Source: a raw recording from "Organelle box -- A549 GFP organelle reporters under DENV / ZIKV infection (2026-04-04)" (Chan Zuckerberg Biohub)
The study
Live human lung adenocarcinoma cells (A549), each well carrying one GFP-tagged organelle marker, were imaged in 3D on a spinning-disk confocal every 6 h, either uninfected or with Dengue or Zika virus. For this marker each condition has two wells and 18 fields.

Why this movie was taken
It is one field of the Zika condition (well B3) in a systematic collection, not chosen for what it shows, so it may be uneventful. Left: GFP-tagged GOLGA2, a Golgi marker, as the archive's maximum projection, which may not span the cells' whole depth; gamma 0.7, fixed contrast, brightest parts can saturate. Right: label-free phase, one plane, reconstructed from brightfield. Five frames, at 0, 6, 12, 18 and 24 h after the first; 0.352 µm per pixel. Filming began a few hours after virus was added; exact delay and dose are not given. No channel reports which cells are infected, and predicted nucleus and membrane channels are not shown. Cells can move, divide or detach unseen between frames. Bleaching, drift and focus are uncorrected. Fields of one well may overlap and are not independent replicates.

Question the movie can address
What, if anything, happens to the Golgi marker and to the cells over 24 h in a Zika-exposed well, compared with uninfected and Dengue wells?

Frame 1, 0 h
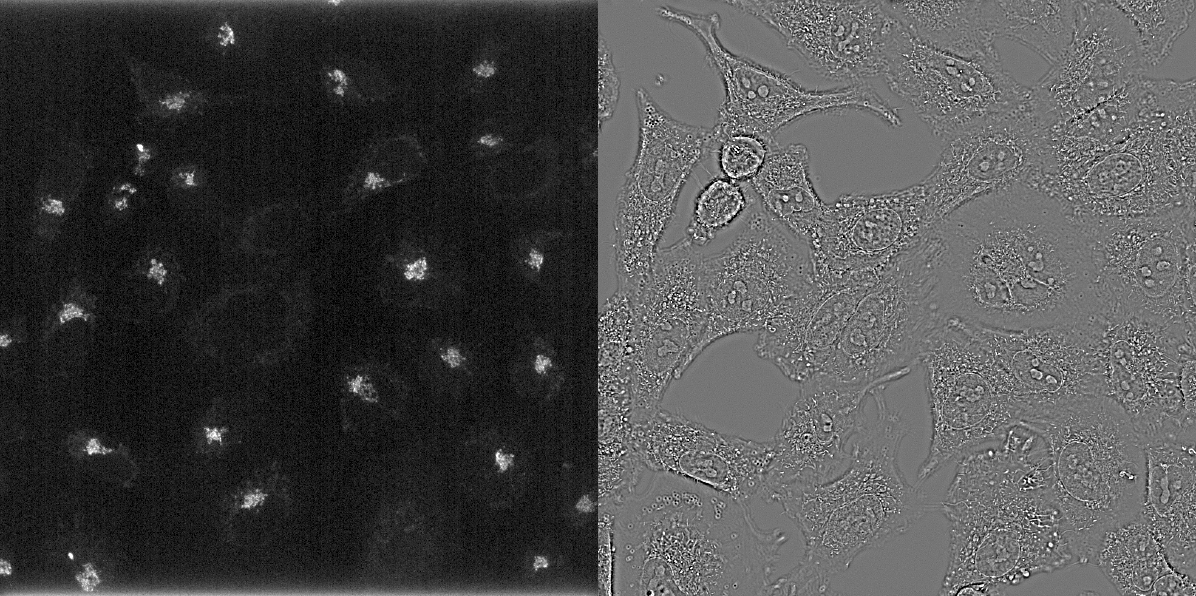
These A549 lung cells carry GFP on GOLGA2 (GM130), a matrix protein on the cis face of the Golgi, where cargo arrives from the ER. In mammalian cells generally, matrix proteins help link Golgi stacks into a ribbon, while microtubules and dynein gather it near the centrosome. Zika replicates on ER membranes, and its new particles mature as they pass through the Golgi, so the experiment asks whether infection disturbs this organelle.

At this first time point, a few hours after virus was added, most cells keep their Golgi gathered: GOLGA2 forms one compact, knobbly cluster per cell, usually beside the nucleus. A few cells show only faint, diffuse signal without a bright cluster, perhaps from low expression or limited projection depth. A broad, flat cell with what looks like several nuclei or one lobed nucleus holds a large cluster among them.

The cells form a spread, subconfluent layer, with intact nuclei and clear nucleoli. Two small, rounded neighbours, each with GOLGA2 in a few separate pieces, are probably daughters rebuilding their Golgi after division, although rounding from stress is possible. Nothing here identifies infected cells, and this compact state could equally belong to uninfected ones; it is the baseline for later change.

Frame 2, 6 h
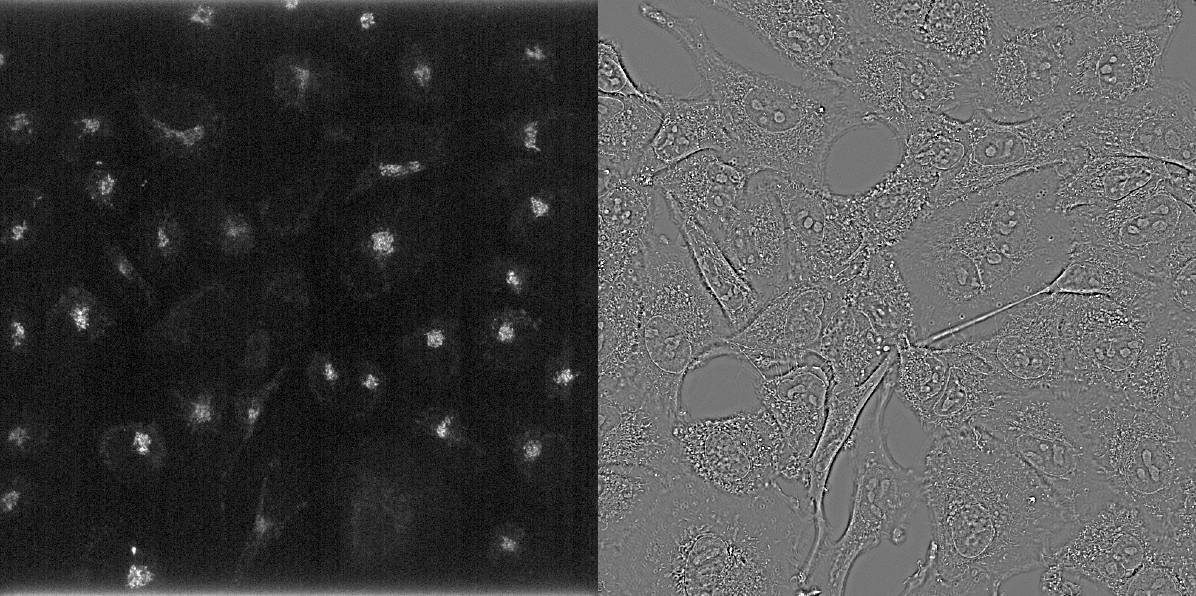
The Golgi stays assembled while the cells around it move and spread. Almost every labelled cell still gathers GOLGA2 into one cluster, so microtubule-based clustering and ribbon linkage are probably still working. In two cells the cluster is stretched into a band or crescent near the nucleus, more likely a reshaped ribbon following cell shape than fragmentation. The multinucleate cell, which keeps its large compact cluster, shows this stability best.

The layer has become more continuous, leaving smaller gaps, and more Golgi clusters lie in the field, through division, migration or both. No small rounded pair remains where it was, and spread cells occupy that area; this favours daughters flattening after mitosis over dying cells, though six hours prevents certain tracking. A few cells are now thin and spindle-shaped, with smaller or dimmer clusters. That could reflect migration, crowding or stress. Nothing yet points to a Zika effect.

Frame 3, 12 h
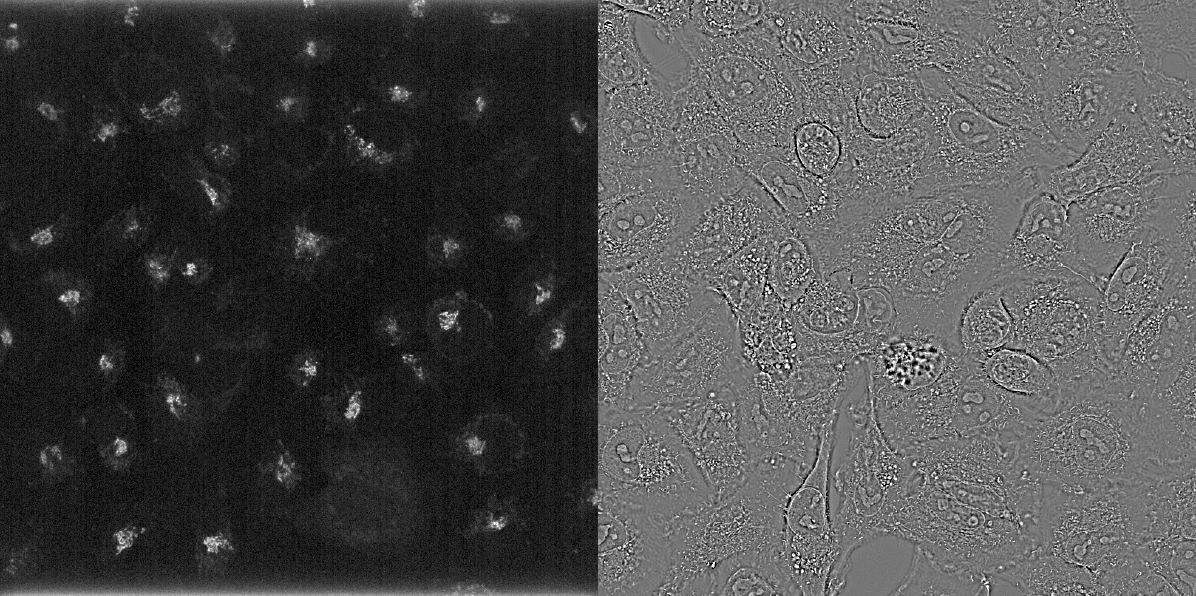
Golgi organisation begins to loosen in some cells, but no cell shows it wholly dispersed. The multinucleate cell, earlier the clearest example of stability, now has a broader, dimmer GOLGA2 cluster with frayed edges. A band above it, probably the one seen at 6 h, has opened into a trail of small pieces. Weaker ribbon linkage or microtubule gathering could do this, through infection, stress or approaching division; ordinary remodelling and focus also remain possible. Most other cells keep one juxtanuclear cluster.

The layer has closed both rounded gaps through spreading, migration and probably division. Two small, rounded neighbours, one with a faint Golgi and the other with a short band, may be recent daughters. One new cell is rounded and packed with coarse, high-contrast granules, suggesting degeneration or death; a GOLGA2 cluster lies at the same place but could belong to a cell beneath. A single such cell cannot be attributed to Zika without comparison wells.

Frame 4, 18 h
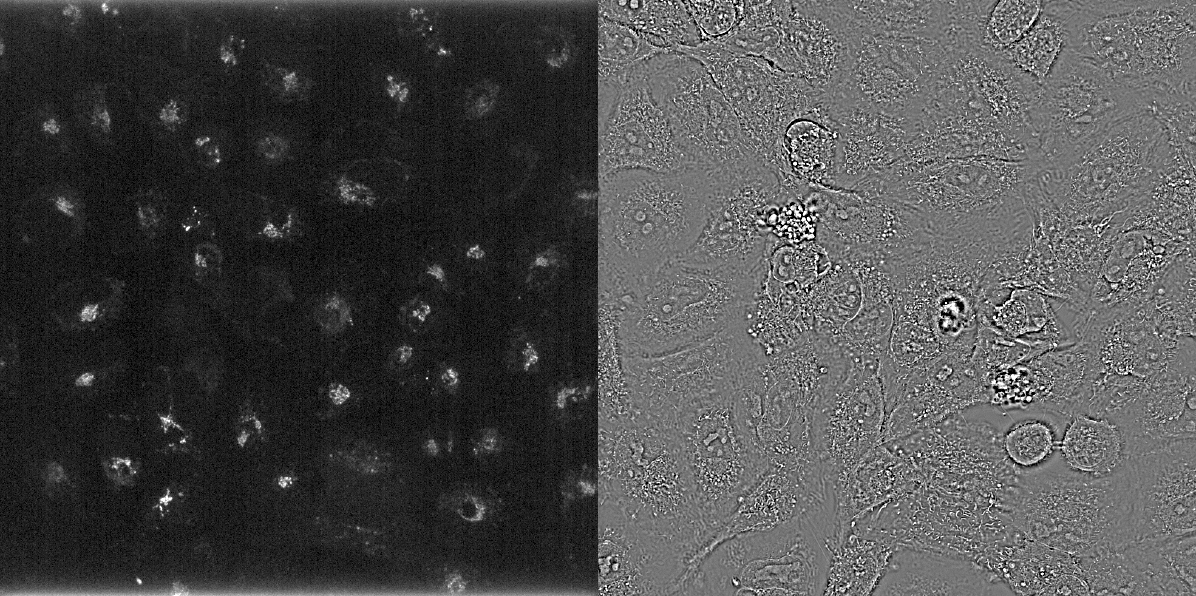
The Golgi is now loosening in many cells that are still attached. About a quarter of GOLGA2 clusters are split into four or more pieces, against roughly one in sixteen at 6 h, and others form open arcs or branched strands. Uninfected fields at the same time keep nearly all their clusters compact, so ordinary stretching with cell shape is unlikely to explain it all; weaker ribbon linkage or microtubule gathering during infection is more probable, though no infected cell is marked. Many cells still keep compact clusters.

In one cell GOLGA2 has broken into separate bright dots, matching a shrunken mass of coarse granules in phase. This cell is probably dying; in apoptosis generally, caspases cut Golgi matrix proteins, so fragmentation here may follow death rather than reveal a specific viral effect. Where the large hazy cell lay, with what looked like two elongated nuclei at 12 h, faint puncta now form two separate bands, perhaps two neighbouring or daughter cells.

A second coarse granular cell and a small, highly refractile body suggest damage is increasing, though the granular cell seen at 12 h may have moved. Division continues: two round cells joined by a thin bridge are probably finishing cytokinesis, each with a small GOLGA2 cluster reassembling. The multinucleate cell cannot be followed confidently.

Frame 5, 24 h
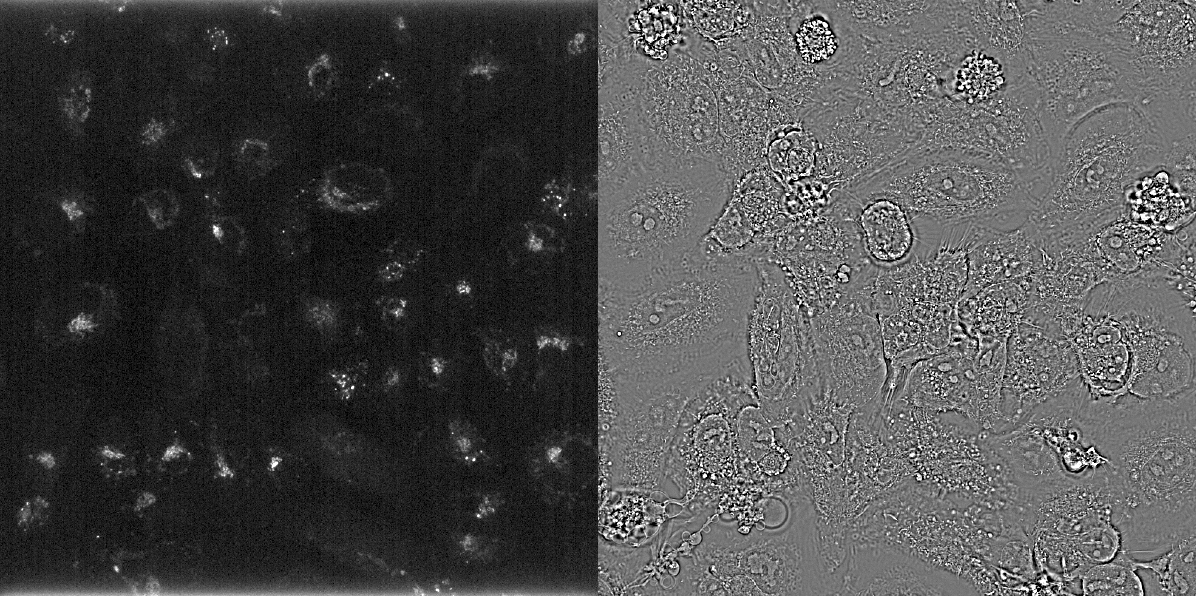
Cell death now spreads through the field, and much of the clearest Golgi scattering goes with it. About seven rounded or shrunken cells are packed with coarse granules, up from about two at 18 h, and one near the lower edge lies among blebs and beaded remnants. In several, GOLGA2 is reduced to separate dots, consistent with Golgi breakdown during death.

Scattering also appears in cells that still look attached: where a compact cluster sat at 18 h, probably in the same cell, GOLGA2 now forms discrete bright puncta. Ribbon unlinking may therefore precede rounding, though an early dying state is possible. A large, healthy-looking cell has its Golgi drawn out along one side of the nucleus as a dim, loose meshwork, broader than at 18 h; this looks more like an unravelling ribbon than full fragmentation.

A smooth oval cell with only haze and a few dots may be in mitosis, when the Golgi normally disassembles. Many neighbours keep compact clusters. Uninfected fields at this time are similarly crowded, yet keep compact Golgi and show almost no coarse granular cells, while Dengue fields also accumulate them. Infection is therefore the likeliest driver of the deaths, though it need not be specific to Zika; in other work, Zika-infected A549 cultures begin rounding at about 24 h after infection [PMC9431523].

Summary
GOLGA2 sits on the cis-Golgi, where matrix proteins and microtubule transport generally keep the stacks gathered near the nucleus. At 0 h most cells held one compact cluster, and this persisted at 6 h while the cells moved, spread and filled gaps. A multinucleate cell kept its large Golgi through both times.

At 12 h some clusters loosened: the multinucleate cell's Golgi frayed, a neighbouring band opened into small pieces, and the first coarse granular cell, probably dying, appeared. At 18 h the loosening reached many attached cells, with about a quarter of clusters in four or more pieces, and a shrunken granular cell held only separate dots; two bridged round cells showed that division continued. By 24 h about seven cells were granular and rounded or shrunken, several with scattered GOLGA2, and some attached cells had punctate or unravelled Golgi. Many neighbours kept a gathered Golgi, so the change was uneven. Cluster brightness also fell in uninfected fields, though less, so part of the dimming is not viral.

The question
In this field the Golgi goes from mostly compact clusters (0 and 6 h) to a mixture of compact, open and scattered forms (12 to 24 h), while granular, probably dying cells rise from none clearly seen to one, about two, then about seven. Five comparison fields help to interpret this. Two uninfected fields, from separate wells, became similarly crowded under the same imaging but kept compact Golgi: none or about one in twenty clusters was in four or more pieces at 24 h, against roughly four in ten here and in a field from the second Zika well. Crowding or imaging alone is therefore an unlikely cause. Coarse granular cells stayed rare without virus but became common in both Zika wells and in two Dengue fields. Golgi loosening was weaker in the Dengue fields, clear in one and slight in the other. Cell death thus goes with infection by either virus, and Golgi loosening is strongest with Zika, as far as one or two fields per well can show. In other work, GM130 becomes diffuse in cells infected with either virus [PMC8648732], and Zika-infected A549 cultures begin rounding at about 24 h [PMC9431523]. Because infected cells are unmarked, the movie cannot show that any single altered Golgi belongs to an infected cell, or whether the virus acts on it directly or through early death.

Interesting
1. Between 18 and 24 h, a compact Golgi became discrete puncta in what is probably one attached cell. Attached cells in the second Zika well also had open, split Golgi by 24 h, so ribbon unlinking may precede rounding, through infection or early apoptosis. I am fairly sure of scattering in attached cells, unsure of order. Imaging every 15 minutes with caspase and viral-protein reporters would test this.

2. At 18 h, one cell's GOLGA2 encircled a dark core about 5 µm across near the lower part of the field. In Zika-infected SNB19 cells, remodelled ER forms a ring-shaped compartment beside the nucleus, with the Golgi on its surface or at its core [PMC8699624], so this could be such a compartment; a projected ring is also possible. Confidence is low. Staining for pericentrin, viral NS3 and double-stranded RNA in 3D would distinguish these.

3. A large flat cell with only hazy GOLGA2 had one nucleus at 0 and 6 h, but its site held what look like two elongated nuclei at 12 h, two bands of puncta at 18 h and two adjacent granular-textured bodies at 24 h. It may have divided unseen, or a neighbour may have moved over it. Faint haze was also present in a few uninfected cells, which suggests low marker expression rather than a viral effect. Confidence in identity is low after 6 h. A nuclear marker and staining of endogenous GM130 would settle both points.

